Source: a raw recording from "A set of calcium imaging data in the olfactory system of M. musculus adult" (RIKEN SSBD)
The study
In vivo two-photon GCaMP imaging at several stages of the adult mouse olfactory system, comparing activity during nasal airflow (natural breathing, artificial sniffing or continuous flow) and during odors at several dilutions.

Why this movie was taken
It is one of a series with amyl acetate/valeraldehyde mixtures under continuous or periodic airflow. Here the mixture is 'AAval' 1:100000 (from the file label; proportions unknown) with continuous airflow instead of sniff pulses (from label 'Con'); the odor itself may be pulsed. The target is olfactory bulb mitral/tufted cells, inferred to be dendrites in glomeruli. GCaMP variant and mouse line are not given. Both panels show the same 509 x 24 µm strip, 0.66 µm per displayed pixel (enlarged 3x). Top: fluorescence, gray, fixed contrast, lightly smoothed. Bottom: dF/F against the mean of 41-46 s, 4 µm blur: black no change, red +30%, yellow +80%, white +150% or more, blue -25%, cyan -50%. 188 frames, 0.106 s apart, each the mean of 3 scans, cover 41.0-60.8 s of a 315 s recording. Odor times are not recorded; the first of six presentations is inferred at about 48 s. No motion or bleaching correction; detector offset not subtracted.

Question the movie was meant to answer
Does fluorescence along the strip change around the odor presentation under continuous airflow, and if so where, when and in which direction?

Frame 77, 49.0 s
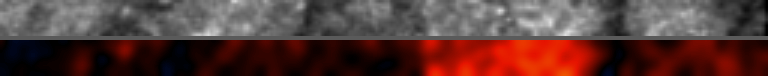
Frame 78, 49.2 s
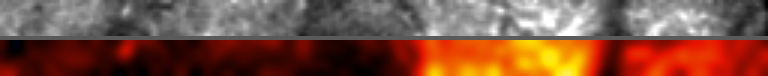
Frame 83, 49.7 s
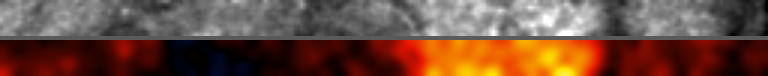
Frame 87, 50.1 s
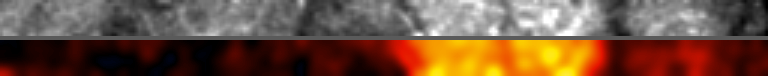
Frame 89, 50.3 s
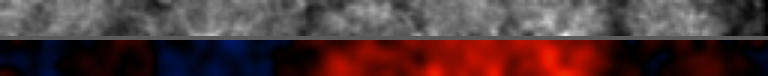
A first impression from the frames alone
Intervening glomerulus fires before its neighbour's response, is restrained during it, and rises as it collapses. This patch bursts 9-12% at 48.6-48.8 s and fades as the large glomerulus ignites. It stays only 4-8% up during the response, with locally negative spots at 50.0 s when every other tuft is at or near its second peak. It then climbs to about 15% at 50.3 s while the large one falls, and is still mildly raised at 51.2 s. Short-axon and periglomerular cells could clamp it, with release or an OFF-type response at the end. This would be suppression hidden as a missing share of the common drive rather than a dip below baseline. Against a fixed reciprocal rule, it stays raised through several neighbour swings later, so any inhibition would depend on strong activation.

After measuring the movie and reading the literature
One glomerulus loses sniff peaks during odor
A small mouse smell-center unit beside a strongly odor-driven one loses height from its sniff-by-sniff peaks during the odor in two movies with rhythmic airflow, but not measurably in the steady-airflow movie first reported, whose bursts before and after the odor did not repeat.

What failed comes first. The finding's sequence, an early burst, restraint and then release, is not repeated: the burst and the release stand out in 0 of 2 other movies of the same field. In the movie itself the restraint is not below the null either, even after correcting for spilled light. Averaging over six presentations, imaging sensory terminals and blocking inhibition could not be done.

The reported values are nonetheless in the pixels. Between a fluctuating glomerulus and a large odor-responsive one, a smaller patch, presumably another glomerulus, shows 9, 12 and 8% at frames 73-75, 2-7% through most of the neighbor's roughly 60% response, and 13% at frame 89. Motion and repeated frames are excluded. But the patch also flashes to 11-12% at frames 58 and 160 without odor. The burst matches these; the offset rise is the largest event, only just.

What survives comes from the two pulsed-air movies. There the patch follows each sniff. When the neighbor ignites, its core falls below the level expected for that sniff phase in 2 of 2 movies, clearly in one (-5.2%, null minimum -2.5) and narrowly in the other (-3.6%, null minimum -3.3). Two of four odor-period peaks are lower than every one of 28 other sniffs in the same movie. Odor-period troughs remain in range and the fluctuating glomerulus keeps its rhythm.

Against this, I chose the core after viewing. Moving the region shows the effect in the lower rows (10 of 10 and 9 of 10 placements) but in only 20 of 25 and 9 of 25 overall, and the whole patch in the second movie is within the null. Rows touching the neighbor's edge brighten, as spilled light would make them, though this is not proved. In the second movie the sniffs just before and after the odor are low too, so timing to the odor is loose there.

Suppression during odor is likely, in one glomerulus over two presentations. That the neighbor causes it through short-axon or periglomerular cells is untested; weaker drive from the patch's own sensory neurons would look the same. Averaging and blur would hide rather than create a dip.

The nearest paper opened, PMC11908152, reports odor-suppressed mitral/tufted glomeruli whose suppression grows with excitation elsewhere. Another explains why suppression shows only over strong ongoing activity, and a third warns that offset rises can reflect sniffing. What remains is a small case of clipped sniff peaks. The record has no paper text, and the probable source, Iwata et al. 2017, was not available to read.

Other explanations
1. OFF or rebound release (about 20%). For: main core residual f88-90 is 10.2% (null max 8.3). Against: 0 of 2 repeats; _46 5.4% (95th percentile 5.7), _48 -4.8%; spontaneous events nearly as large.
2. No suppression; slow drift in sniff-peak height (about 20%; the simplest reading of main). For: low sniffs flank the odor in _48, and whole P there is within null. Against: core results in both periodic movies and the -4.6% peak in _46.
3. Receptor-level inhibition or antagonism rather than lateral inhibition (about 30% of the cause, if suppression is real). Untested: no sensory terminals, no blocker.
4. Spilled light makes the odor-period values (about 40% for main's small positive values, about 10% for periodic). It explains positive values and the positive top rows. It adds light, so it cannot create negative residuals, and it is too small for the offset rise.
5. Motion, focus or splicing (<3%): jitter <=0.1-0.2 display pixel, no repeats.
6. Changed airflow or breath (<10%): the fluctuating tuft stays rhythmic.
7. Early burst triggers or predicts the neighbor (<5%): 0 of 2.

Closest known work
Nearest opened: PMC11908152 (passages read): odor-suppressed M/T glomeruli by two-photon in awake mice; suppression grows with excitation elsewhere. Same: some glomeruli suppressed while others are excited. Left as new: only the loss of airflow-driven sniff peaks in one glomerulus beside an active one, not seen in the passages read.
PMC12236928 (passages read): M/T cells suppressed by earlier-activated glomeruli. Differs: optogenetic tests, awake, cells.
PMC6597857 (passages read): artificial inhalation; detecting GCaMP suppression depends on baseline activity; cites Economo 2016 for more suppression at 2 Hz. Differs: cell bodies, 0.25 Hz.
PMC6367436 (passages read): strong lateral inhibition from few unorganized glomeruli. Differs: optogenetics, electrophysiology.
PMC13116878 (passages read): glomerulus-specific basal activity permits decreases to odor.
PMC3610170 (passages read): apparent offset responses can follow sniff bursts.
PMC7335155 (abstract only): antagonism in sensory neurons, a rival cause.
PMC3578271 (abstract only): juxtaglomerular neurons code offset; different cells.

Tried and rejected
Gray-panel dF/F gave inflated amplitudes, since the display black point is unknown; replaced by the color panel. A sniff template was meaningless in main (R2 about 0.01), so main was judged against its own windows. The method finds the 0.6 s rhythm in both periodic movies (fluctuating tuft R2 0.92, 0.88).
Could processing produce it? The 3-scan mean limits timing to about 0.1 s and cannot make these slower changes. The 4 um blur mixes P's edge with B and pushes P upward, which hides suppression. The gray panel, with only light smoothing, gives the same sign and significance in the core, but is the same raw data. Color decoding is approximate (median misfit 3-8, 99th percentile 29-45 RGB units). The excerpt keeps one of six presentations, so a chance coincidence in main could look like a sequence. Null windows overlap, so they are fewer than they seem.
Searches for offset release in M/T glomeruli gave no direct match.

